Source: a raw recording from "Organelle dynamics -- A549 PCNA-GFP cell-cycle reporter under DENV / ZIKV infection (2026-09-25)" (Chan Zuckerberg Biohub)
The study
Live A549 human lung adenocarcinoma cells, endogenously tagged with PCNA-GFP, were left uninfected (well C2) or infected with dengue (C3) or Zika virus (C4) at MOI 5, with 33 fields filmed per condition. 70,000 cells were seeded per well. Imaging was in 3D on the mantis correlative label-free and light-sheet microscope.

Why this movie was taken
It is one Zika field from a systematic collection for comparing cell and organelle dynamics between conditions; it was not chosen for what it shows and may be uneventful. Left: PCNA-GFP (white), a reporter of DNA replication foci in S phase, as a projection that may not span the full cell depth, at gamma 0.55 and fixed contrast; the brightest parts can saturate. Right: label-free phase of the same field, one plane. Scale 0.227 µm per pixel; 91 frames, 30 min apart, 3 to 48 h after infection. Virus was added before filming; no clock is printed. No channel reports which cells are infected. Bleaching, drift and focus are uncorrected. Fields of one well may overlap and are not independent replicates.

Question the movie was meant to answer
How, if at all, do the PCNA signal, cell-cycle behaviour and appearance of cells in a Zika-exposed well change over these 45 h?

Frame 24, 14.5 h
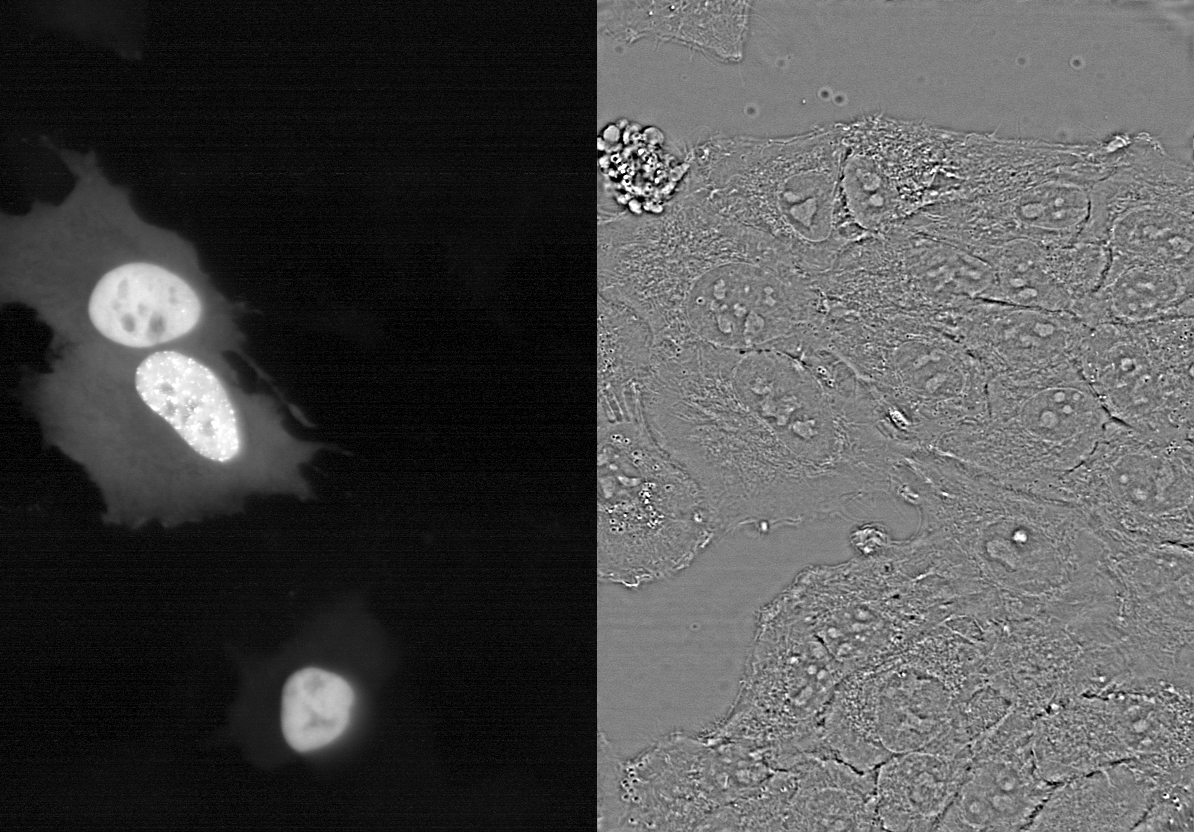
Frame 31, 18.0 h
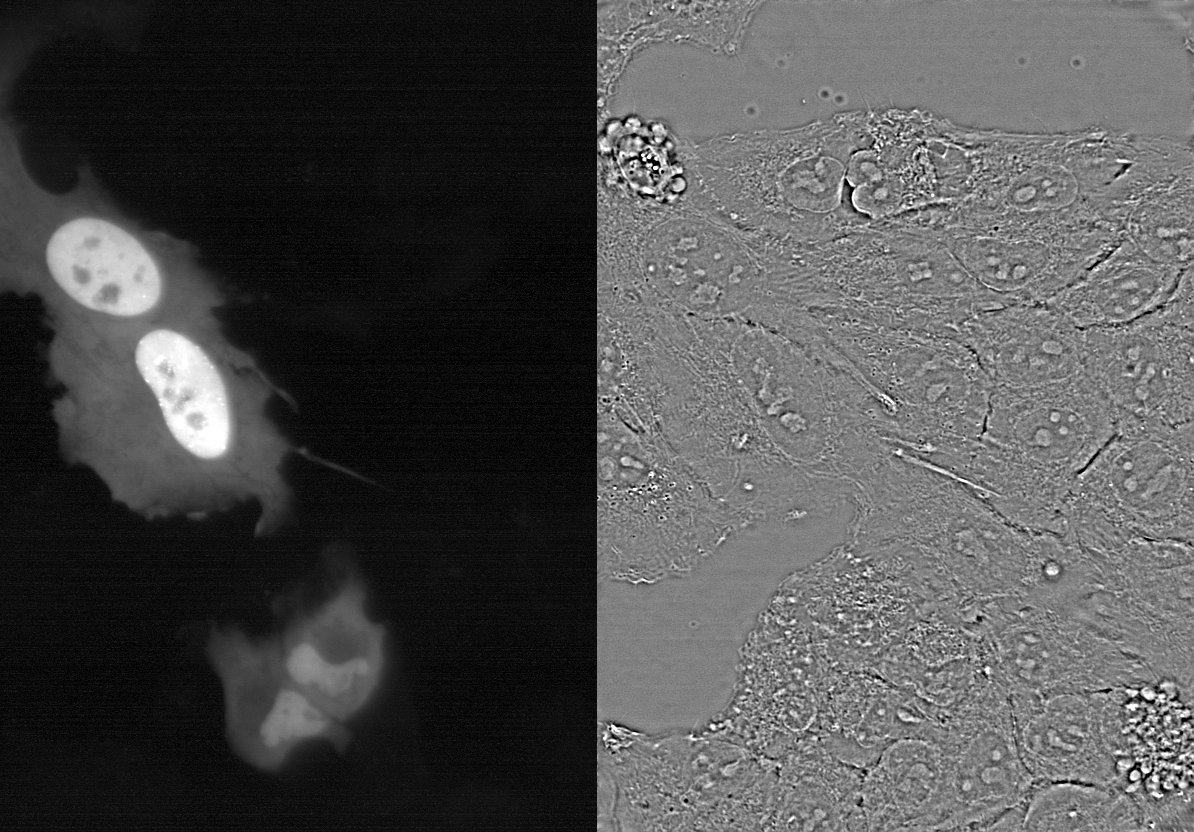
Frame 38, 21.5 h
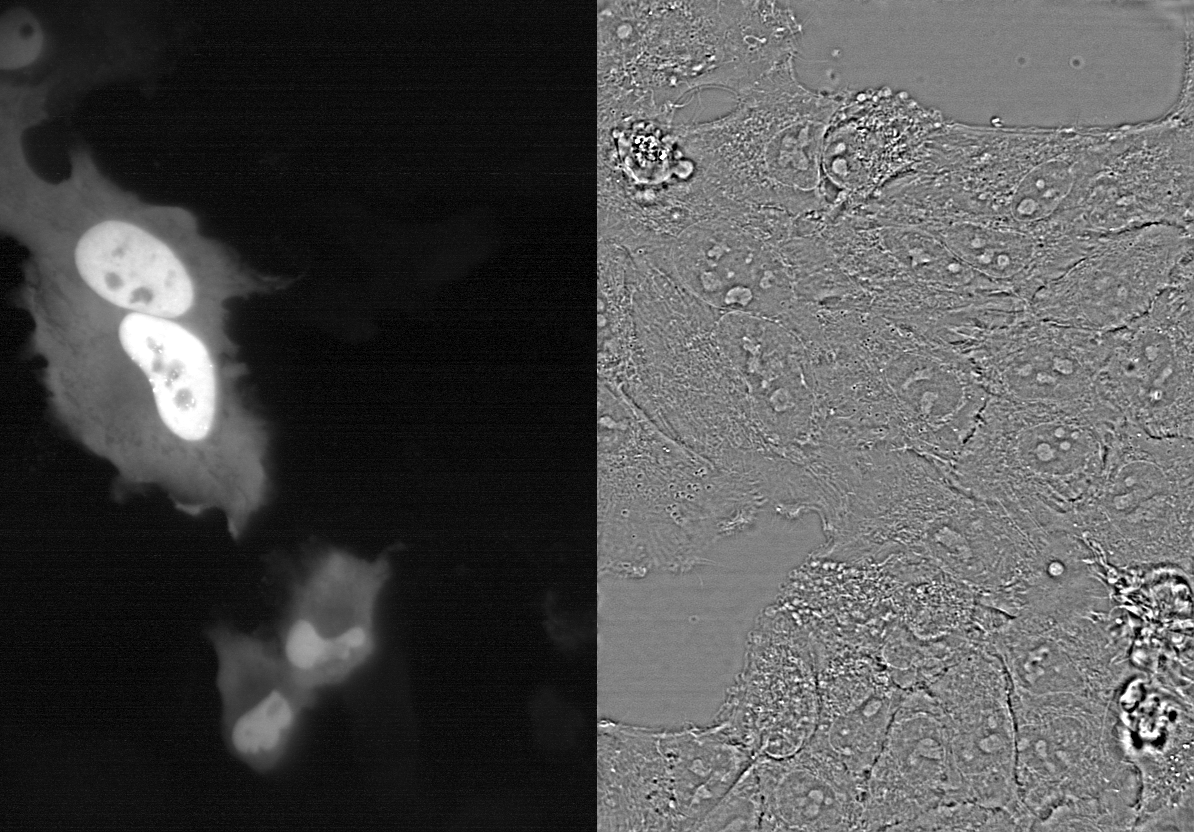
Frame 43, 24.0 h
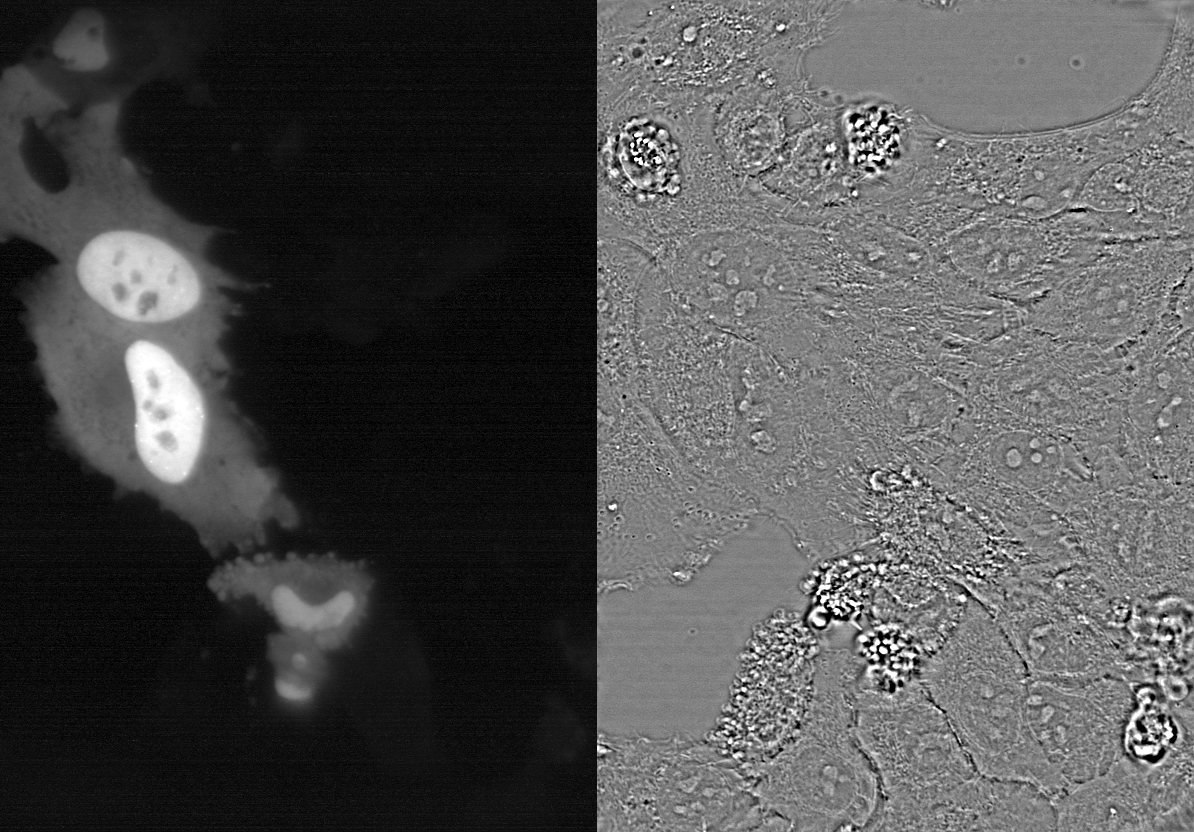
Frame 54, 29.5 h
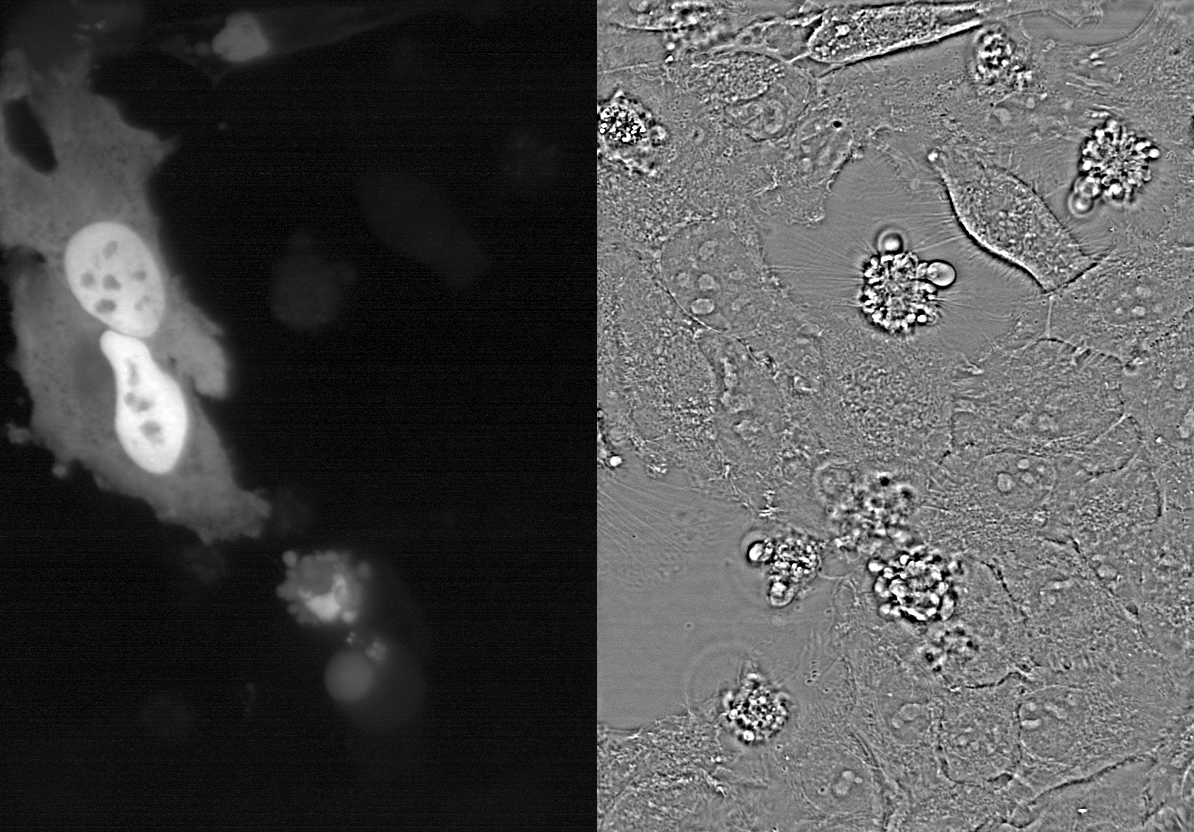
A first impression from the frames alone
A cell that finished S phase stays interphase and motile for about 34 h while its nuclear PCNA declines. Frames: the last replication foci fade by about 14 h. The nucleus then stays intact and focus-free to 48 h, while the cell keeps ruffling and ends with a broad lamella. Its nuclear PCNA dims over this time, yet the touching middle nucleus stays very bright to 35 h under the same illumination, so bleaching alone does not easily explain the contrast. The lower cell divided about 2 h after losing its foci. Established: durable G2 arrest can become cell-cycle exit with replicated DNA, and PCNA is an E2F target that falls on exit. Inference: this may be a living 4N exit (p21 or p53 type) in a Zika-exposed well, rather than a paused G2. Its infection status and its state before 3 h are unknown.

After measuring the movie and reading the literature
Cell stalls 34 hours after DNA-copying spots fade
In a Zika-exposed well, one cell lost its DNA-copying spots at about 13.5 h and neither divided nor died for the remaining 34.5 h, while 18 of 18 scored cells in three uninfected movies divided within 1.5 to 5.5 h; whether the virus caused this, and whether the cell had finished copying its DNA, is untested.

The tests that would establish the claim, viral antigen, DNA content, p21 and cyclin B1 in this cell, cannot be done on these movies, and no uninfected cell of similar PCNA brightness was available. What follows is one cell's fate, set against counts.

A dividing cell copies its DNA in S phase, pauses in G2, then rounds up and divides. With PCNA-GFP, copying appears as nuclear spots that become large clusters late in S and then vanish. The first reader noticed one cell in a Zika-exposed well that lost its spots and never divided.

That stall is real. The upper cell was followed in every frame. Its spots are gone by about 13.5 h, and for 34.5 h the nucleus stays whole and smooth while the cell ruffles and extends a lamella. In three uninfected movies 18 of 18 cells rounded up 1.5-5.5 h after spot loss. The lower cell of the same field did so in about 2 h.

The dimming argument is weaker than stated. Integrated nuclear PCNA first rises, falls between about 22 and 34 h, then is nearly flat, ending at its mid-S value, while the nucleus spreads. The projection may add to such swings. The touching middle nucleus was still in S phase, partly saturated, and also dimmed after its peak. A relative loss of about 30% remains, part of it while that neighbour was still gaining PCNA. PCNA loss has been used as a sign of exit; a plateau is not clear exit.

'Finished S phase' is uncertain too. Comparison cells ended S with spots covering about a third of the measured area, then lost them abruptly, even under the stalled cell's brightness ceiling. In the stalled cell they dwindled. Four-copy DNA is not shown.

The middle cell also never divided and died at about 35.5 h. In all, 4 of 11 Zika-well cells seen losing spots failed to divide, against 0 of 18 controls. The failures are late: none of 3 divided after about 22 h, against 10 of 10 late controls; before that 7 of 8 divided, against 8 of 8, the upper cell being the exception. This hints at a virus-linked block but fits the named cell poorly, and the split was chosen afterwards in one well per condition. Three of five undivided cells carry 2-4 times normal PCNA in large nuclei; the other two do not.

Nearest known is collapse from G2 to a tetraploid arrest after DNA damage; p21-dependent G2 arrest is known in A549. Zika activates p53 in neural progenitors, though another study found unscheduled mitosis. No paper accompanies this record.

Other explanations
1. Pre-existing aberrant, near-tetraploid or PCNA-overabundant cell stalling regardless of virus (about 40%). For: integrated PCNA about 4,350 (U), 5,800-6,800 (M) and 6,000 (C4_0264) against about 1,300-2,450 in dividing control G2 cells; areas about 317-465 against 215-300 square um. U and M may be sisters (inference). Against: both stalled C4_0113 cells have ordinary PCNA (about 2,000; about 1,300 at frame 40). No such bright cell occurs among the 18 controls: untested.
2. Ordinary long G2: unlikely (<5%), 34.5 h against a control maximum of 5.5 h.
3. S phase aborted or slowed, DNA incompletely copied (about 35%, overlaps with the best explanation). For: U and M lack large late clusters. Against: abundant free PCNA and saturation lower spot contrast, though clipped comparison cells still show clusters; the C4_0113 cell stalled after normal clusters.
4. Bleaching, focus or projection explains the dimming. Strong bleaching is disfavoured by the plateau from 34.5 to 48 h unless new synthesis balances it; shared swings and flattening explain part.
5. Missed division or identity swap: not seen at 30 min sampling.
6. Endoreplication: no foci return.

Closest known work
NEAREST: PMC12316910 (opened, passages). DNA damage in G2 causes p53/p21-dependent mitosis bypass and arrest in a tetraploid G1-like state for up to 48 h; p53/p21-null cells hold G2 for about 20 h. Same: long non-division. Differs: RPE1 FUCCI, damage drug, no virus. Left as new: only one such living cell in a Zika-exposed A549 well, with an atypical end of replication foci and retained PCNA.
PMC11876327 (opened, passages): A549 with mRuby-PCNA; p21-dependent G1 and G2 arrests in TP53-wild-type lung cancer cells; 1 of 20 aphidicolin-treated cells arrested in G2. Same line and reporter type; no virus.
PMC5464964 (opened, passages): endogenous PCNA falls gradually over 48 h on serum starvation and marks quiescence; foci grow to a maximum at the end of S. Here PCNA plateaus and U's foci do not reach that maximum; HeLa showed no loss on starvation or confluence.
PMC5133962 (opened, passages): Zika gives p53 activation and genotoxic stress in neural progenitors, poorly correlated with viral antigen; fixed cells.
PMC9093132 (opened, passages): Zika causes unscheduled mitotic entry with inactive checkpoints in neural progenitors, the opposite direction.
Abstract only: PMC9606669, PMC3899331 (live imaging of Vpr G2 arrest), PMC5473577 (rotavirus S/G2 arrest), PMC5418196, PMC6156224.

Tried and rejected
First segmentation leaked into M or cytoplasm; redone, and frames 46-58 still mis-split the touching nuclei, so were excluded. Summing the U+M pair gave no usable values after frame 13. Raw foci index is biased by saturation in bright nuclei; replaced by area fraction with comparison cells clipped to the same ceiling. Fisher tests are kept only as description. For the C4_0113 cell lost at 22.5 h, later automatic masks were fragments, so only its frame-40 PCNA is used. PROJECTION: it may not span the cell and can change brightness and integrated totals as a nucleus flattens or shifts in depth, so PCNA trends are provisional; it could hide a few foci but would not plausibly hide a division. Bleaching was not independently calibrated. Dengue and two C4 movies were not opened (limit of 5). Marker stains (viral antigen, DNA, p21, cyclin B1) cannot be run.

